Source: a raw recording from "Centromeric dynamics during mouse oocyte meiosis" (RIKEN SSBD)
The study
Confocal time-lapses of mouse oocytes in meiosis, covering SUMO, PIAS ligases, Sgo2 and PP2A at centromeres, and centromeric cohesion.

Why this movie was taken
The record does not say. It is one of several recordings of oocytes in which dominant-negative PIAS is tethered to kinetochores by a fusion to CENP-C through a Rec8 fragment. Some carry a fragment that is cleavable by its name, others a non-cleavable one (nc), presumably for comparison. This oocyte expresses the non-cleavable version, mNeonGreen-PIAS(dn)-Rec8f(nc)-CENP-C. Left panel: fluorescence, a maximum projection of 10 planes 2.6 µm apart, so depth is lost; green is the fusion, magenta is H2B-mCherry (chromosomes). Right panel: transmitted light, middle plane only. Field 30 µm, 0.119 µm per pixel. 161 frames, about 5.86 min apart, 0 to 937.1 min; the stage at the first frame is not recorded. 14 frames are missing and black. Whole-field jumps are probably the microscope re-centring. Images are smoothed, gamma 0.8, with one fixed contrast per channel, so a weak channel may show mostly background; bleaching is uncorrected.

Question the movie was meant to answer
With the non-cleavable tether, where is the fusion signal relative to the chromosomes over time, and how do the chromosomes behave? (Inferred from the record.)

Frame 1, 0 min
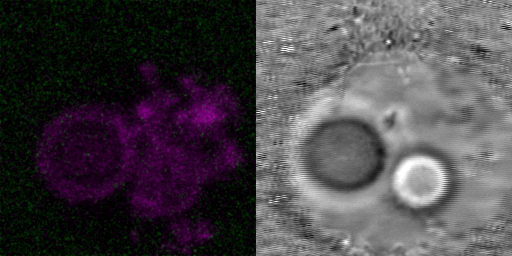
This is a mouse oocyte still in prophase I arrest, with its nucleus (the germinal vesicle) intact: the smooth nucleoplasm is clearly set off from the granular cytoplasm. H2B-mCherry shows decondensed chromatin, forming a shell around the large dark sphere, about 9 µm across and probably a nucleolus, and spreading into brighter clumps nearby. Rimming of the nucleolus is typical of oocytes nearing meiotic competence. The smaller refractile sphere carries a weaker chromatin rim of its own, so it is more likely a second nucleolus-like body than an injected oil droplet.

When arrest is lifted, CDK1 activation normally breaks down the nucleus, chromatin condenses into 20 bivalents, and a spindle aligns them. Separase then cleaves Rec8 along the arms at anaphase I, while Sgo2-PP2A keeps centromeric Rec8 dephosphorylated and uncut, so sister chromatids stay paired until meiosis II.

The fusion uses CENP-C to bring dominant-negative PIAS to centromeres, presumably to oppose local SUMO ligation. Its Rec8 linker is non-cleavable, so separase should not release it, and any later loss would need another explanation. For now there are no centromere-like foci. The mNeonGreen channel is faint but about three times higher over the cytoplasm than over the nucleus, so some fusion may already be made and kept outside the nuclear envelope, although cytoplasmic autofluorescence would look the same.

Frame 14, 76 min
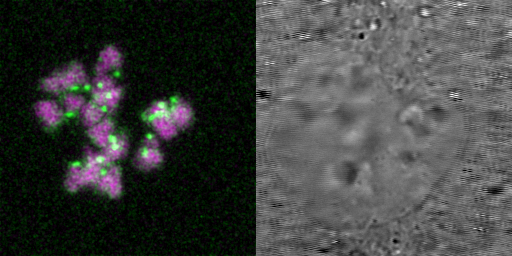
The oocyte has left prophase arrest and entered meiosis I. Both nuclear spheres are still present at 29 min but gone by 35 min, when the sharp nuclear edge has also blurred, consistent with CDK1-driven nucleolar disassembly and germinal vesicle breakdown. Their joint loss supports reading the smaller sphere as a second nucleolus-like body. By 53 min the chromatin has compacted into bright clumps, and by 76 min these begin to resolve into separate bodies, presumably bivalents. They remain scattered, with no metaphase plate, in a still granule-poor area.

The fusion appears as chromosome-associated foci between 35 and 41 min, immediately after breakdown, and the foci brighten until about 60 min. Many lie at chromatin edges by 76 min, as expected for CENP-C targeting to mouse telocentric centromeres. At 35 min the former nuclear area also loses much of its deficit relative to the cytoplasm. The order fits breakdown giving cytoplasmic fusion access to chromosomes, although new translation or local concentration could add to it. A broader haze over chromatin rises with the foci and is strongest at about 64-70 min; it could be arm binding or projected out-of-focus signal.

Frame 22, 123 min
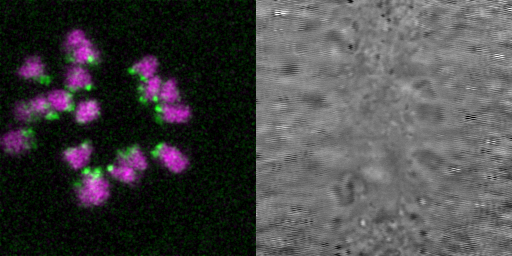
The oocyte is moving into early prometaphase I, its chromosomes separating and spreading outward. Joined clumps at 76 min resolve into more distinct bodies by 94-100 min, and by 123 min these form an open ring around a chromosome-free centre, with the compact right-hand cluster unfolded into an arc. Many fusion foci now face inward and the arms outward. In other mouse oocytes, an apolar microtubule mass forms first, and chromosomes move along its surface toward the rim of the future equator, the "prometaphase belt" (PMC12457643). The same probably happens here, though no spindle is labelled and the projection hides depth.

The remaining nuclear contour, still traceable at 76 min, fades by 94 min, so the old nuclear space was cleared more slowly than the earlier blurring suggested.

The fusion stays at centromeres, sometimes as paired foci on one body, as a bivalent's two homologous centromeres would give. Its foci hold their brightness apart from frame-to-frame scatter, while the haze over the arms falls to about half its 64-70 min level. Because the H2B signal does not fall and the foci keep theirs, depth or bleaching alone would not explain the change. Fusion is probably leaving the arms while staying at centromeres, and separase activity would not be expected yet.

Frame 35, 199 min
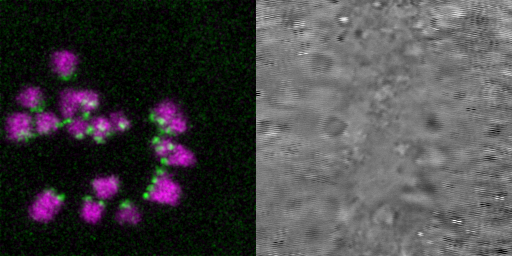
The oocyte is still in prometaphase I, about 2.7 h after germinal vesicle breakdown, with bivalents shifting around a chromosome-free centre but no metaphase plate. Through 187 min they keep the ring, moving gradually; between 187 and 199 min one bivalent on its upper side apparently moves about 3 µm relative to its neighbours into a row, leaving a gap. Microtubule motors could drive this as a spindle becomes bipolar, but no spindle is labelled and rotation in depth would look similar.

The fusion remains in foci, many still facing inward, so inner centromeres and outer arms still fit a prometaphase belt. One isolated bivalent shows foci at opposite ends at 135-164 min and is elongated at 164 min, perhaps from opposing pulls on its homologues, but it rounds up by 187 min, so stable biorientation is unproven.

The two pools of fusion behave differently. Foci dim only slightly by 199 min, as expected for a tether uncut before anaphase, whereas the haze over the arms keeps falling, to about a fifth of its 64-70 min peak, with chromatin as bright as before. Selective loss from arms, or a falling unbound pool, fits this better than bleaching of the whole fusion.

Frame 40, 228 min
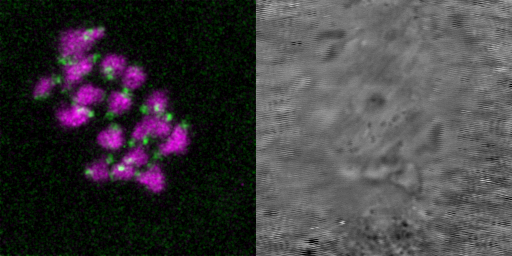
The oocyte is in mid-prometaphase I, about 3.2 h after germinal vesicle breakdown, and its bivalents are reorganizing from an open ring into a broad oblique band. The chromosome-free centre persists through 211 min and is smaller at 223 min. By 228 min bivalents lie across it, and the formerly isolated one has apparently joined them. The band is roughly 12 µm wide, too loose for a metaphase plate.

In the granule-poor cytoplasm, faint striations crossing the band are clearest at 223-228 min and may be spindle fibres. Several bivalents have fusion foci on opposite sides, including an elongated one at 223 min and a central one at 228 min, whose foci lie roughly along the striations. This suggests a spindle becoming bipolar and pulling homologues apart; control mouse oocytes settle into a stable bipolar spindle 3.4 ± 1.3 h after breakdown, after several attempts (PMC7253481). A prometaphase belt tilting edge-on would look similar, so true congression is unproven.

The fusion remains at centromeres, its foci about a fifth weaker than at 152-199 min, and no homologues visibly separate. With no anaphase, this decline is not evidence of cleavage; bleaching, turnover or less favourable depth could each contribute.

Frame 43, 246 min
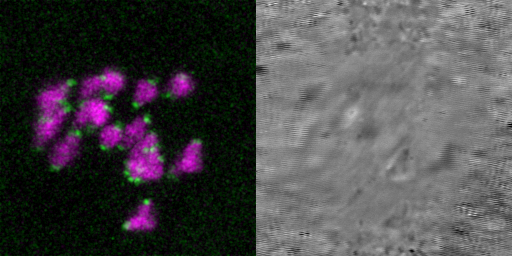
The oocyte is still in prometaphase I, about 3.5 h after germinal vesicle breakdown. Bivalents come under tension along a common axis, yet they disperse instead of forming a plate. By 246 min several are elongated with fusion foci at opposite ends, all on nearly the same oblique line as the faint cytoplasmic striations. This supports a bipolar spindle pulling homologues in opposite directions, and makes a simple tilting of the prometaphase belt less likely.

Alignment is not stable, however. Between 240 and 246 min one bivalent apparently shifts about 5 µm relative to its neighbours, ending well apart from them, roughly along the stretch axis. Its two foci remain on one chromatin body, so this looks like displacement of a whole bivalent, not homologue separation. Unbalanced or changing kinetochore attachments could cause it, since other mouse oocytes repeatedly correct attachments at this stage, but swapped identities or rotation in depth remain possible.

The fusion stays at centromeres, without clear loss.

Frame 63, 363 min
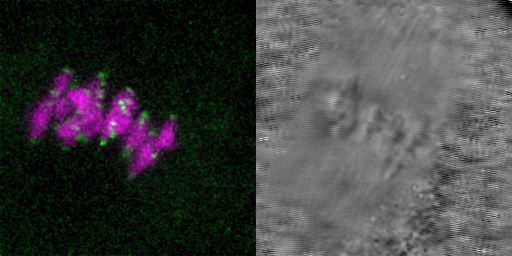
The oocyte has brought its bivalents into a loose metaphase I plate, about 5.5 h after germinal vesicle breakdown. The dispersal at 246 min was transient: the displaced bivalent has apparently rejoined the group by 264 min, consistent with a corrected attachment, although its identity cannot be followed with certainty. By 287 min many bivalents are stretched and nearly parallel, with fusion foci at opposite ends. Outlying bivalents then draw closer, and the band is compact by 346 min, though still staggered at 363 min.

Faint striations now run parallel to the stretched bivalents through the granule-poor cytoplasm, strengthening the case for a bipolar spindle. Its fibres probably pull homologous centromeres toward opposite poles while arm cohesion distal to crossovers resists, producing the stretch. No homologues have visibly separated.

The fusion remains centromeric, mostly along the plate's two pole-facing edges. Several foci look dimmer at 363 min, but bleaching or depth could explain this, and without anaphase it is no evidence of cleavage.

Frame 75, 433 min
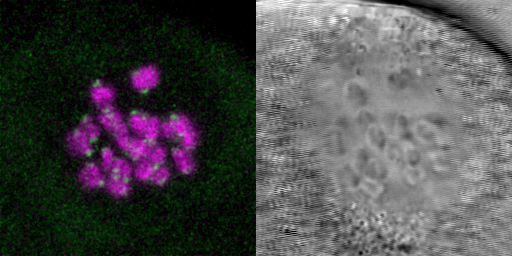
The spindle has probably rotated as a unit, so the metaphase I plate is now seen nearly face-on, about 6.7 h after germinal vesicle breakdown. The plate stays edge-on through 398 min. From 404 to 410 min it opens into a broad array whose bivalents are still elongated and parallel but along a changing axis, and by 416 min most look round, as stretched bivalents would when viewed end-on. The group is about 15 µm across, similar to the earlier plate's length, and the granule-poor zone looks rounder with no clear striations, which also fits.

Spindle turning or rolling of the whole oocyte could do this. The nearer cell edge may reflect spindle migration toward the cortex, but a changed focal plane would look similar. Loss of tension with dispersal remains possible; one chromosome lies apart from 416 to 433 min and may be poorly aligned.

The fusion keeps its centromere-like foci, and no two chromosome sets move apart, so nothing indicates anaphase.

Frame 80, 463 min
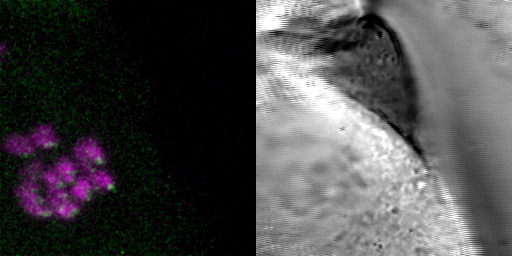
The oocyte enters anaphase I about 7 h after germinal vesicle breakdown, its bivalents splitting into two chromosome sets. The outlying chromosome rejoins the group in projection by 451 min as spindle-like striations reappear, supporting a tilted spindle over lost tension. By 457 min two sets lie about 12 µm apart along these striations. Such abrupt, near-synchronous separation implies that separase has cut arm Rec8, releasing homologues; spindle elongation probably widened the gap.

Two chromatin bodies lag between the sets at 457 min. One has a fusion focus facing the farther set, as if its centromere is leading it there. Late resolution or merotelic attachment could explain them; their fate is unseen.

The fusion persists as foci in both sets at 457 min, no weaker than just before separation. This fits a tether separase cannot cut, but does not prove it: an oocyte carrying the cleavable version also shows foci on its separating sets. At 463 min a field jump leaves one set with foci and a fragment of chromatin at the edge. The wedge outside the cortex shows no chromatin, so polar body extrusion is unproven.

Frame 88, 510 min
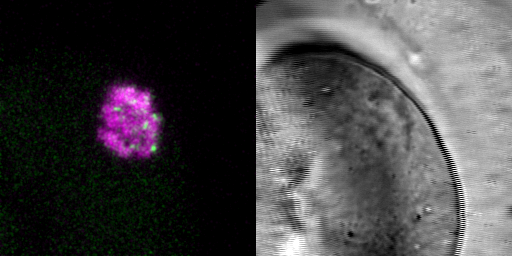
The oocyte completes chromosome segregation and is probably extruding the first polar body, the chromosome set in view lying inside it. By 469 min the cortex bulges over this set, and by 480 min its outline curves far more tightly than that of a whole oocyte, which is about 80 µm across in mouse. The inward bend at the bulge's base at 486 min suggests a cleavage furrow, but abscission is unseen. The wedge dismissed at 463 min may have been part of this bulge.

An elongated chromatin body still trails toward the sister set at 469 min. By 480 min no separate laggard remains, and a tip on that side of the mass is absorbed by 510 min, so it probably joined this set. The other set leaves view, so equal segregation cannot be checked.

The chromosomes pack into a mass about 8 µm across, as in telophase. Fusion foci persist, many toward the outer cortex as expected for centromere-led movement. H2B brightens together with them, so packing or a shallower position probably explains their clearer appearance. Their retention is compatible with an uncleaved tether, but foci also survive anaphase I in oocytes with the cleavable version, so it cannot tell the two apart.

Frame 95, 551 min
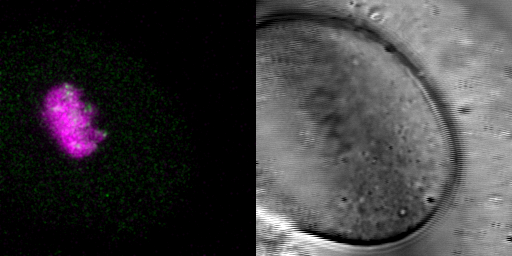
The oocyte's separated chromosome set stays condensed, with no sign of a nucleus re-forming, as expected when meiosis I leads into meiosis II without an interphase. The compact mass described at 510 min is better read as a flattened disc seen nearly face-on. At 521-527 min it is broad, and by 545 min it is a bar about 10 by 4.5 µm, probably the same disc turned edge-on, although further compaction could contribute.

In this view the fusion foci line the cortex-facing side of the disc, matching centromere-led movement toward the pole. At 551 min a chromatin tip with its own focus projects that way. Foci look weaker then, but overlap in projection or depth could explain it, and some clearly remain.

The chromosomes also lie farther from the cortex, perhaps because the compartment rotated or they moved inward. Its tightly curved outline, about 27 µm across and converging at the base, strengthens the case for a first polar body, though abscission remains unseen.

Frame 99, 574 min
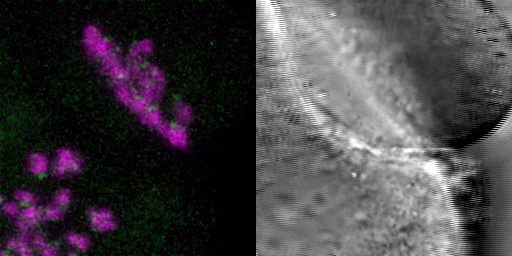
The oocyte's first division now looks like complete furrowing, with the two chromosome sets loosening in separate compartments. The missing sister set comes into view at 568 min, and by 574 min a bright boundary, meeting a deep notch at the surface, lies between the sets. It curves around the compartment followed since 510 min, supporting the polar body reading, although abscission cannot be resolved.

The polar body's chromosomes open from a compact bar about 10 µm long into a thinner strip of 14 µm at 568 min and 17 µm at 574 min. A chromatin arm reaching toward the outer cortex at 556 min is followed by looser loops and separate bodies on that side. Residual microtubules may spread them, though a changed view could contribute. The oocyte's set consists of distinct, still-condensed bodies without a plate, suggesting early prometaphase II; they are presumably dyads, but cannot be counted.

Weak fusion foci remain on both sets, consistent with an uncleaved tether.

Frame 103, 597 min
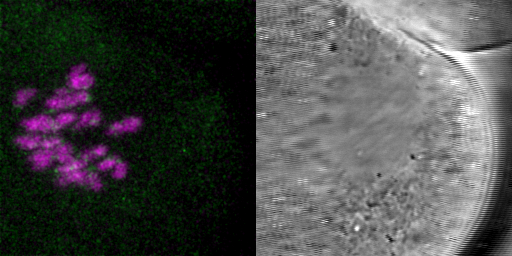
The oocyte is building its second meiotic spindle, and its chromosomes are beginning to line up under tension in prometaphase II. They are distinct, mostly rounded bodies at 580 min and draw closer by 592 min. By 597 min many are elongated and nearly parallel, in a staggered array about 15 µm across. Faint striations in the granule-poor cytoplasm, visible from 586 min, run close to the same axis. Opposing pulls on sister kinetochores, held together by protected centromeric cohesion, probably produce this order. The sharp change after 592 min could partly be rotation into a side view, because the cell boundary also shifts. One body still lies off to the side, so no metaphase II plate has formed.

The polar body's chromosomes resolve into separate condensed bodies at 580 min, then leave the field, so their later state is unknown.

Fusion foci stay clear on several of them through 586 min. In the oocyte they are weak at 597 min but not absent, and intact dyads cannot be told reliably from single chromatids.

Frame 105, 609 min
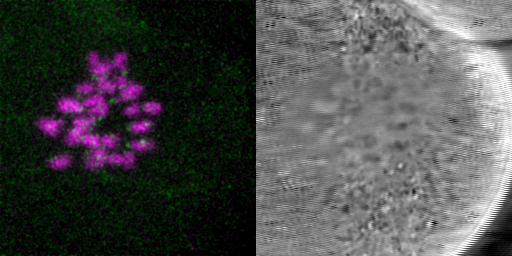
The oocyte remains in prometaphase II. The parallel order seen at 597 min was brief, and its chromosomes now surround a chromosome-free centre. By 603 min many bodies look shorter and rounder, and by 609 min they form a loose, uneven ring within an array about 15 µm across. The striations are still faintly visible at 603 min but not clear at 609 min, so spindle rotation toward an end-on view could explain both changes. Alternatively, early attachments have been released for correction, in which case the opposing pulls inferred at 597 min were not stable.

Several fusion foci now lie beside the opening, notably at the inner ends of two elongated bodies whose arms point outward. Centromeres engaging a central microtubule mass, with arms pushed away, could produce this.

Roughly twenty chromatin bodies can be distinguished, which fits mostly intact dyads better than widespread separation into single chromatids, but overlap prevents a true count. The fusion persists weakly at centromeres.

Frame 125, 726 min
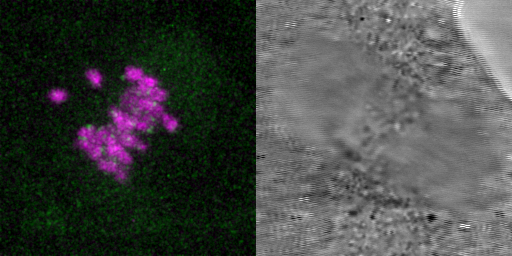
The oocyte is gathering its chromosomes into a loose metaphase II plate, but single small bodies repeatedly fail to hold alignment. The group narrows from about 11 µm deep at 633 min to 7 µm at 709 min, and by 726 min it lies between two granule-poor zones with faint striations, fitting a bipolar spindle seen side-on. This supports rotation or remodelling at 609 min over lasting loss of bipolarity, as does the near-immediate bipolarity of meiosis II spindles in other mouse oocytes (PMC7253481).

Misalignment begins early. From 621 to 703 min one or two small bodies lie on one side, at distances that swing between about 6 and 13 µm from the group's centre. None is seen at 709 min. By 715 min one lies on the opposite side, and at 726 min two do, 7 and 9 µm from the plate centre. Being on one side argues against ordinary anaphase II. They could be dyads mono-attached to one pole that then switch attachment, or single chromatids whose centromeric cohesion failed; rotation in depth could also bring different bodies into view.

The fusion stays weakly but steadily at centromeres in the group. Some outliers carry one clear focus, notably at 621 and 650 min, and none shows a resolved pair. Chromatin glimpsed beyond the boundary at 638-650 min probably belongs to the polar body.

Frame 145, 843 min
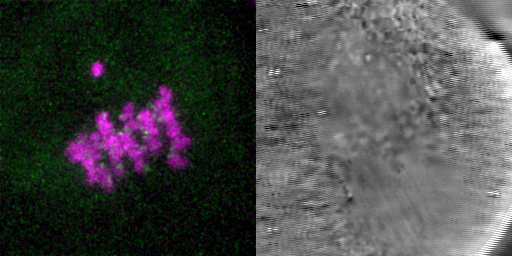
The oocyte forms a metaphase II plate but does not stabilize it, because a few small bodies keep travelling away from it and back. The band tightens by 785 min to about 14 by 6 µm, then loosens and is again staggered at 843 min. No two sets move apart, as expected for an oocyte that normally waits at metaphase II for fertilization.

Between 750 and 761 min a body on one side moves outward from about 9 to 12 to 16 µm from the plate centre, roughly 0.6 µm/min, the sort of run a kinetochore pulled toward one pole would give. By then two bodies also lie well off the plate on the other side, and one of these apparently reaches about 16 µm at 767 min. Both sides then come closer, to about 11 and 8 µm at 785 min, while the plate looks more edge-on, so tilting alone does not explain the return. From 767 to 826 min at least one body lies on each side; at 843 min only one is visible. They could be single chromatids that cannot biorient because centromeric cohesion failed, or mono-attached dyads; identities cannot be followed securely between frames.

Fusion foci remain weak but present in the band, several in its interior, where paired sister centromeres would lie. At 750, 797 and 802 min an outlier carries one clear focus, at 797 min at its plate-facing end; no resolved pair is seen, so their composition stays unsettled.

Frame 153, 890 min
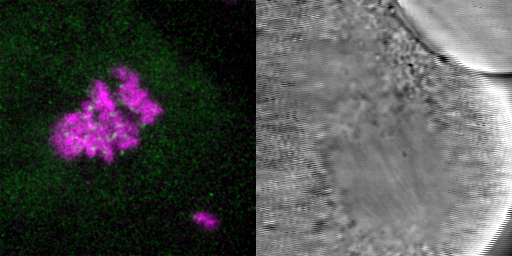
The oocyte remains in metaphase II with an unstable plate, and one chromosome body now travels steadily away from it. The outlier seen at 843 min is gone by 849 min and none is visible at 861 min. By 867 min a small round body lies on the opposite side, about 7.6 µm from the plate centre. It is about 12 µm away at 873 min, 15 µm at 879 min, 16 µm at 884 min and 17 µm at 890 min, slowing from roughly 0.7 to 0.15 µm/min. The speed and end point resemble the run on the other side at 750-761 min. Microtubule pulling toward one pole, without an opposing attachment, would explain the movement. The body also elongates, and at 879 min it shows a faint single fusion focus at its plate-facing, trailing end, which simple centromere-led poleward pulling would not predict. A single chromatid and a mono-attached dyad both remain possible.

The main group stays together, so this is not anaphase II. Its chromosomes are nearly parallel at 867-873 min, then part along a cleft by 890 min, while spindle-like striations persist beside them. Weak fusion foci remain inside the plate, suggesting that many sister pairs are still intact.

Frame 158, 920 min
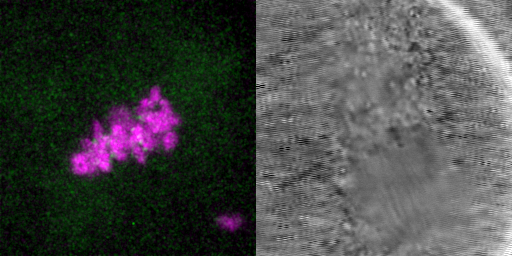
The oocyte draws its main chromosome group back into a metaphase II plate, while the outlier stops moving and does not rejoin it. The cleft seen at 890 min narrows as chromosomes close up, and the group changes from about 9 µm deep to a band roughly 14 by 5 µm at 914 min, with a ragged edge still at 920 min. Striations now cross the granule-poor zone nearly perpendicular to the band, so bipolar spindle forces are probably aligning the chromosomes, although a turn toward edge-on view would add to the narrowing.

The outlier stays about 16 µm from the plate centre throughout, near the far edge of that zone. Its travel therefore ended around 890 min, as expected for a body pulled to a pole without an opposing attachment. It still lacks a clear fusion focus, so chromatid or dyad remains undecided.

Weak fusion foci persist inside the band, where cohesed sister centromeres would sit. Nothing indicates anaphase II.

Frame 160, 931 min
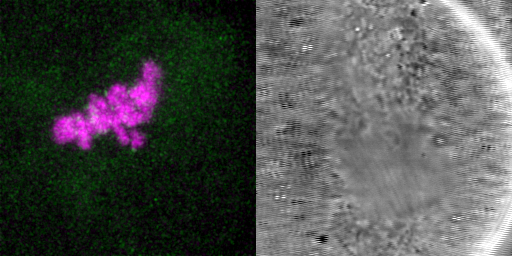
The oocyte probably brings its stray chromosome back to the metaphase II plate, reversing the poleward displacement. After holding about 16 µm from the plate centre, the outlier lies about 10 µm away at 925 min, a return of about 1 µm/min. By 931 min no separate body is visible, while two short bodies project from the same side of the plate. A faint fusion focus, near the detection limit, appears at the outlier's plate-facing tip at 925 min, suggesting that its centromere leads, as when microtubules from the opposite pole capture it or a kinetochore motor carries it inward. Rotation in depth could shorten the apparent distance, and merging is inferred.

A stay near the pole is therefore not final, as the returns after 767 min already suggested. Return fits a correctable, mono-attached dyad, but a single chromatid can also move back and forth.

The main group remains together, opening into two rows at 925 min and narrowing again by 931 min, with one end drawn out. Foci are clear between the rows, then weaker as chromosomes overlap. Spindle striations persist, and nothing indicates anaphase II.

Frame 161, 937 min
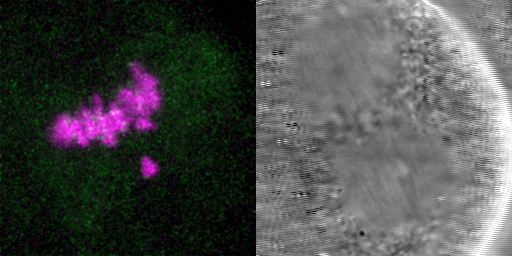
The oocyte ends the movie in metaphase II with a bipolar spindle, but still without stable chromosome alignment. One small body again lies off the plate, about 7-8 µm from its centre, on the side where two bodies projected at 931 min. If it is one of these, it moved about 3.5 µm in one interval, similar to the earlier fast poleward movement, so the return I inferred was brief at best. Repeated capture and loss of attachment would explain this, but granule-poor zones now flank the plate on both sides, so the spindle may have tilted into view and exposed a body hidden before.

The main band stays together but bends, with no anaphase II. Fusion foci persist inside it, while the outlier shows none clearly, leaving dyad or chromatid open. The fusion thus remains at centromeres through both meiotic stages seen here, and its metaphase II foci have not faded since about 600 min. Oocytes with the cleavable version also keep foci this late, so retention does not show by itself that the tether stayed uncut.

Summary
Mouse oocytes release chromosome cohesion in two steps. Arm Rec8 is cut at anaphase I, while Sgo2-PP2A protects centromeric Rec8, which normally persists until anaphase II.
- Entry: This oocyte leaves prophase arrest at about 29-35 min, when its two nucleolus-like bodies vanish. Fusion foci appear on the condensing chromatin by 41 min, consistent with cytoplasmic fusion gaining access at nuclear breakdown.
- Meiosis I: The bivalents probably form a prometaphase belt by 123 min. They stretch along a common axis by 246 min, form a loose plate by 346-363 min, and are seen nearly face-on by 416 min.
- Division: Homologues separate by 457 min, presumably through separase. One set enters a probable polar body, with a furrow-like boundary by 574 min; abscission is unproven. The visible chromosomes stay condensed, with no nucleus re-forming.
- Meiosis II: The remaining set shows brief parallel order at 597 min, spreads around a clear centre at 609 min, and forms a loose plate by 709-726 min. From 621 min on, one to three small bodies repeatedly leave it and return, until 937 min. Anaphase II never occurs.

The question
The movie answers this partly. The fusion sits in centromere-like foci at chromosome edges (41-246 min) and along the metaphase I plate's pole-facing sides (363 min). It remains on both sets at 457 min, in the polar body (551 min) and, weakly, mainly inside the metaphase II band (726, 937 min). Focus contrast roughly halves from about 117 (94-170 min) to 50 at anaphase I, then is about 31-42 and level from 597 min. Most weakening therefore precedes separase activity. Oocytes with the cleavable tether in this dataset also keep foci after anaphase I, and one has metaphase II foci of similar contrast, so persistence alone does not show that the tether stayed uncut. Homologues still separate, but metaphase II alignment is unstable.

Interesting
1. Chromosome bodies shuttle away from the metaphase II plate. They are present from 621 min. Outward runs from 9 to 16 µm (750-761 min) and 8 to 17 µm (867-890 min) start at 0.6-0.7 µm/min, and returns follow. Several carry one resolvable fusion focus, never a pair. They could be single chromatids after weakened centromeric cohesion, or mono-attached dyads. Such bodies occur in 71-82% of frames 250-350 min after homologue separation in three non-cleavable oocytes, and in 82%, 17% and 0% in three cleavable ones; the first of these largely aligns later. This hints at an effect of the non-cleavable tether, but the oocytes are few and stray polar body chromatin could inflate the counts. I am confident of the misalignment, not of its cause. Chromosome spreads with centromere counts, plus Rec8 staining, would decide.
2. The fusion leaves chromosome arms but not centromeres in prometaphase I. Haze over chromatin falls about fivefold (64 to 199 min) while foci dim only slightly and H2B does not fall. Two other oocytes, one of each version, do the same. Loss of arm binding or a shrinking unbound pool could explain it. I am fairly confident of the change, not of the mechanism. FRAP, and a CENP-C fusion without PIAS, would test it.
3. Chromatin lags at anaphase I. Two bodies lie between the separating sets at 457 min. Merotelic attachment or late arm resolution could explain them. I am fairly sure of the lag but not of its cause or any link to the later outliers. Faster imaging with labelled microtubules and cold-stable attachment assays would help.

